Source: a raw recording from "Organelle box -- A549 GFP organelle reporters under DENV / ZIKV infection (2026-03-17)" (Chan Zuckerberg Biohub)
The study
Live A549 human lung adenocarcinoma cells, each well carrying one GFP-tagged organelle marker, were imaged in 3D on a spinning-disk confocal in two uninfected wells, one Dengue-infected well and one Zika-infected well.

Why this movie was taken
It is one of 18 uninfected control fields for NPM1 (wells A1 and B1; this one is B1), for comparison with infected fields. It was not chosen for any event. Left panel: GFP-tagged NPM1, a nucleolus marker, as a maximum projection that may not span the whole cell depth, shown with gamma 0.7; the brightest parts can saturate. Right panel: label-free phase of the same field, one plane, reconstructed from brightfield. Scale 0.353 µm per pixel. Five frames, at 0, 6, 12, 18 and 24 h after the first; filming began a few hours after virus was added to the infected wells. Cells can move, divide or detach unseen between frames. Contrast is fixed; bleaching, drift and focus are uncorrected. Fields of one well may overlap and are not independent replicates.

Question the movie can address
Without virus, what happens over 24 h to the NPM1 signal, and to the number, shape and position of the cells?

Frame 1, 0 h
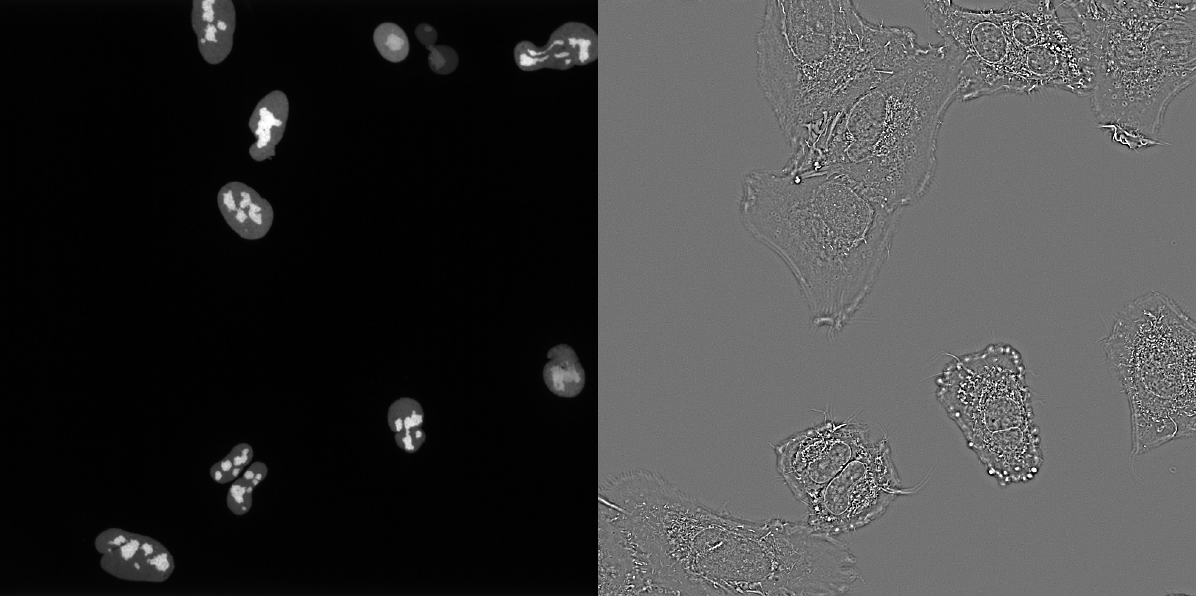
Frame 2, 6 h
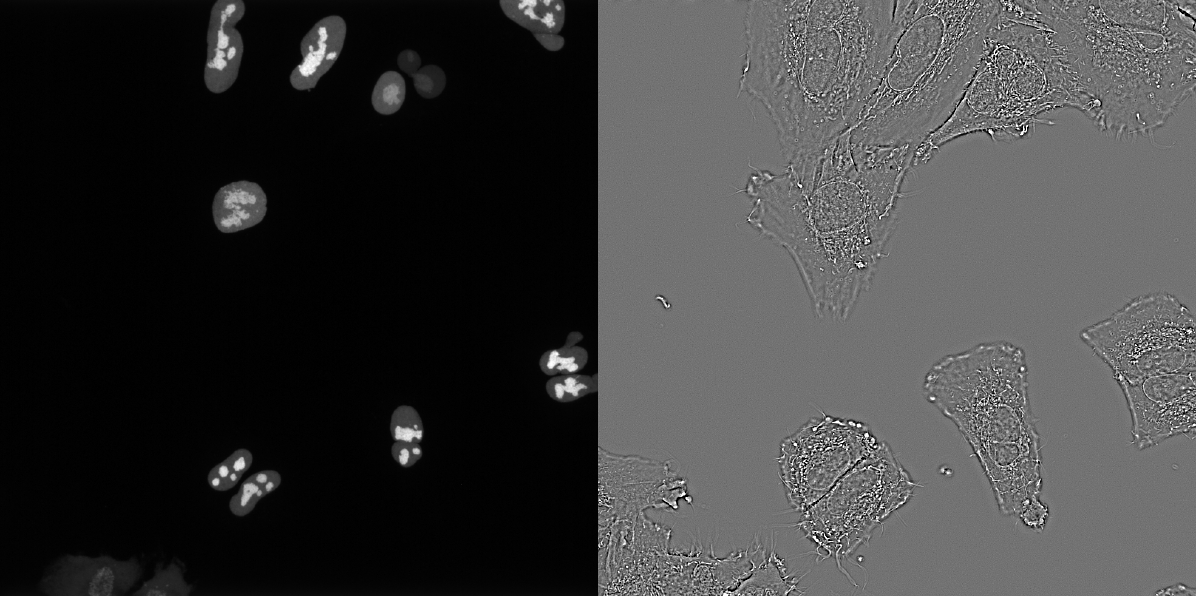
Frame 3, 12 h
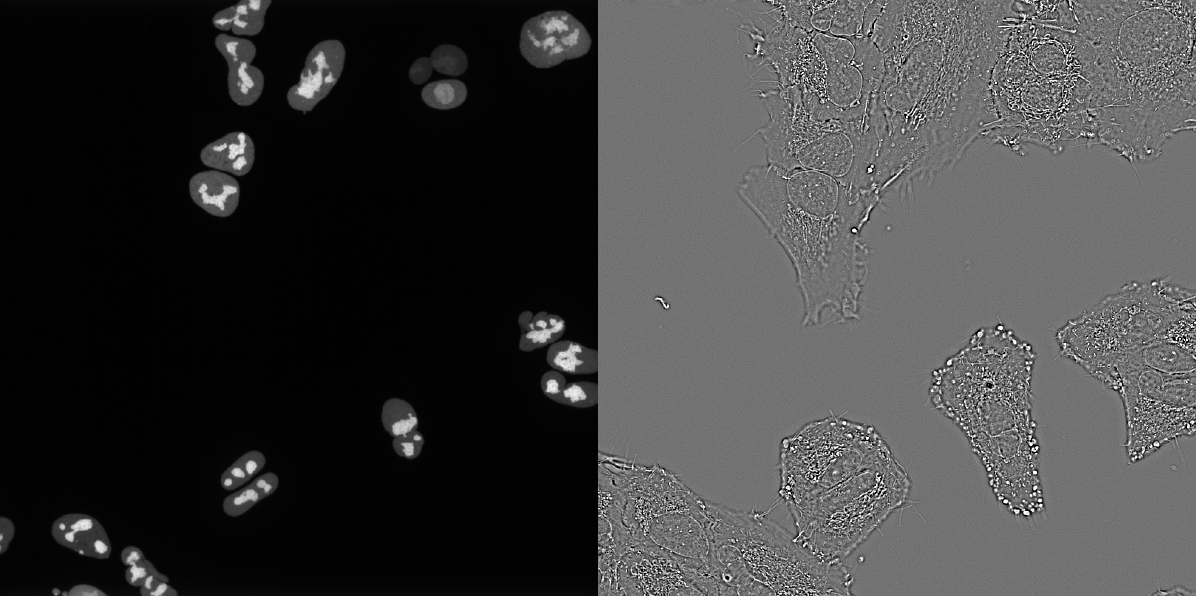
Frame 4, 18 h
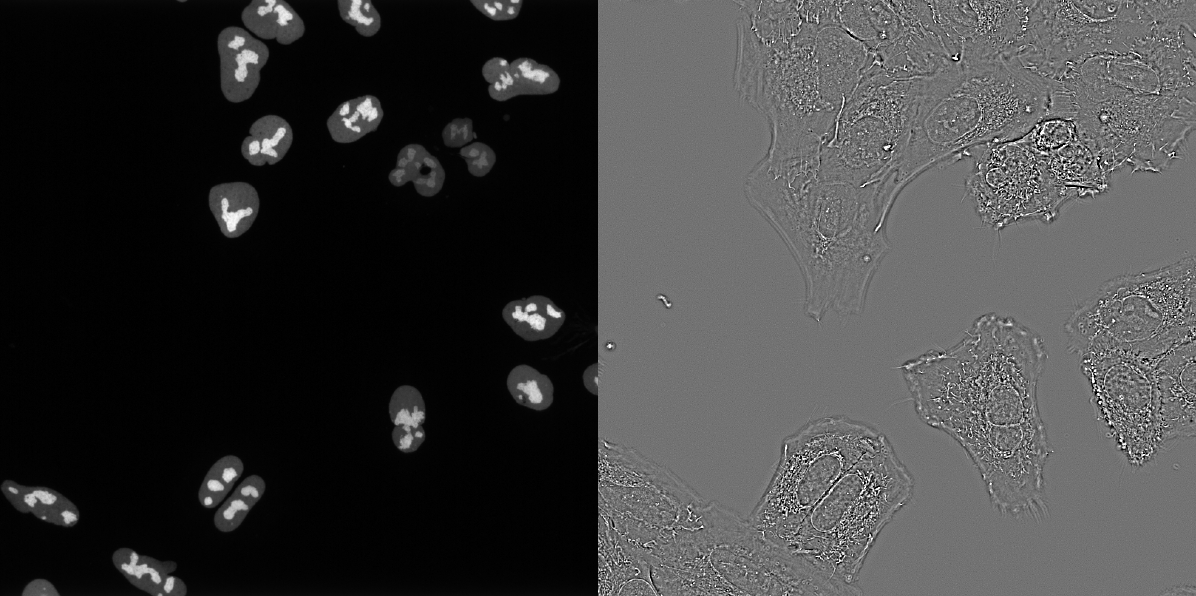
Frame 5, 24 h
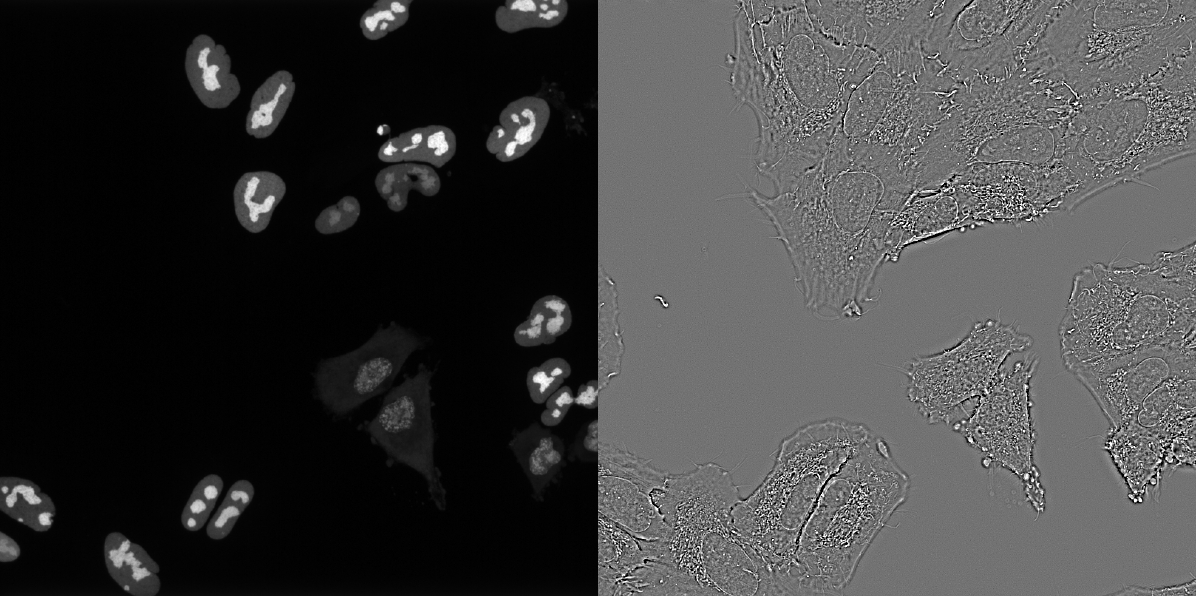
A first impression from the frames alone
Daughter cells re-occupy the mother's footprint, down to its individual corners, after probable division. Seen: the upper group's lower cell has a pointed tip toward the open substrate and a second corner at its side. Both stay at nearly the same places from 0 to 24 h, although its single frayed nucleus gives way to two between 6 and 12 h. The isolated cell's upper tip, side corner and tail at 18 h are close to the corners of its two daughters' combined outline at 24 h. A small curled particle on the substrate stays fixed from 6 to 24 h, so stage drift is not hiding movement. Known: mitotic cells can keep retraction fibres and some integrin adhesions, which guide respreading. Inference: the mother's adhesion sites or deposited matrix act as a spatial memory, which would explain why these cells barely travel despite dividing. The earlier notes do not mention this.

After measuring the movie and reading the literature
New daughter cells stand in their mother's outline
In three of five measured cell divisions the daughters covered nearly the same ground as their mother, an already known behaviour, but cells that were not dividing kept their outlines about as well, so the movie does not show a special memory of place.

The movie does not show that division leaves a spatial memory. The needed test, more overlap in dividing than in non-dividing cells, came out against it: in 0 of 5 measured divisions was overlap clearly greater. The other needed test, imaging through mitosis with adhesion and membrane labels, cannot be run on these data.

What is seen is narrower. Cells in culture usually round up to divide. In 3 of 5 measured divisions, all in this field, the cells present 6 h later cover nearly the mother's footprint or free edge (IoU 0.850, 0.851, 0.877). The clean case is the isolated cell at 18-24 h. It becomes two cells with NPM1-GFP in the cytoplasm, and cytoplasmic NPM1 soon after mitosis is established knowledge. Their joint outline matches near the ceiling of 0.871. Rotating it gives a mean of 0.56 and shifting it 10 µm gives 0.57. The side corner moves 0.5 µm and the tail 1.1 µm, but the top moves 4.4 µm. The right-hand cell is cut by the field edge. In the tip cell, division is probable rather than seen, one daughter alone holds the tip, and the lowest tip point wanders by about 16 µm.

Several measurements count against the claim. The isolated cell gave 0.764, 0.835 and 0.778 when not dividing, and relative to its area ceiling the 12-18 h interval is as good as the division. A non-dividing pair gave 0.885 to 0.936. The side corner of the isolated cell jumped 11.4 µm between 12 and 18 h, so only the latest outline is matched. In another well, one dividing cell abandoned 30 µm of its tip (IoU 0.65-0.66), and a pair gave 0.718.

Artefacts do not explain the match. A fixed particle stays within 2 px from 6 to 24 h, though 0-6 h is not checked. Eroding the masks keeps the pattern. Outlines come from a single phase plane, so the GFP projection is not involved.

Rounding, retraction fibres and adhesions were not observed, so the mechanism is inferred. It is already published: PMC7614879 states that daughters re-occupy the mother's footprint along retraction fibres and uses the same index, and PMC10920918 shows adhesions that anchored mitotic fibres becoming focal adhesions on respreading. The dataset has no paper.

What might be new is only that KRAS-mutant A549 can do this, although acute Ras-V12 reduces it in MCF10A. Five hand-picked events, two of them poor matches, cannot establish it. The score is low: a known behaviour, not separable here from slow cells.

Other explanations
1. Slow cells that barely move, no mitotic memory: not excluded; about 25% as sole cause for the isolated cell, 50% for the tip cell. For: non-dividing overlap is as high or higher. Against: full rounding, if it occurred, would need some guidance back, but rounding was not filmed.
2. Incomplete rounding, so the edges never left: compatible with everything seen, untestable at 6 h; overlaps with the best explanation.
3. The second nucleus of the tip cell is an immigrant: about 10%; two abutting nuclei of similar brightness replace the frayed one in the same place.
4. Drift or repeated frames: rejected for frames 2-5 (particle within 2 px, other cells move); drift is not checked for 0-6 h.
5. Segmentation halo: rejected for the isolated cell; 3 or 6 px erosion keeps the pattern.
6. Patterned or damaged substrate: nothing visible supports it; not excluded.

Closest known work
Nearest, PMC7614879 (opened): states that daughters respread along retraction fibres to re-occupy the mother's interphase footprint (citing Dix 2018, Mali 2010) and measures it by Jaccard index; induced Ras-V12 reduces it. Same: phenomenon, interpretation, metric. Different: MCF10A cells, division followed through mitosis, not A549 at 6 h.
PMC10920918 (opened): αVβ5 plaques that anchored mitotic retraction fibres become focal adhesions when respreading daughters reach them. Same: proposed mechanism. Different: other cells, labelled adhesions.
PMC10225744 (opened): reticular adhesions are stable; cites Lock 2018 on attachment during mitosis. Background.
PMC10104879, PMC9106588, PMC7521479 (abstracts only): mitotic adhesion and retraction fibres.
PMC5116131 (abstract only): A549 has KRAS G12S.
Mali 2010, Dix 2018 and Lock 2018 are known only through citations in opened papers; searches for Mali did not retrieve it.
Left as new: at most the cell line.

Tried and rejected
Whole-field mother-daughter statistics were not attempted: texture segmentation failed in dense frames (last frames of two other fields). Shift and rotation nulls show that the match is real in position and orientation, but they do not separate memory from slowness. A granular cell elsewhere gave IoU 0.32 (centroid shift 23 µm), but its mask more than doubled in area and its identity or merging is unsure, so it is not used; if valid, it would show that some interphase A549 cells do move. The other3 tip measurement was capped by its window edge and discarded. Summed GFP on a gamma-encoded projection was not used for lineage. Windowed IoUs depend on window size and are compared only within the same window, except for the pair used as a rough non-dividing control. Projection: outlines come from one phase plane, not the GFP maximum projection, so projection cannot create the match; faint thin edges out of that plane could be missed, and the 6 h sampling hides rounding.

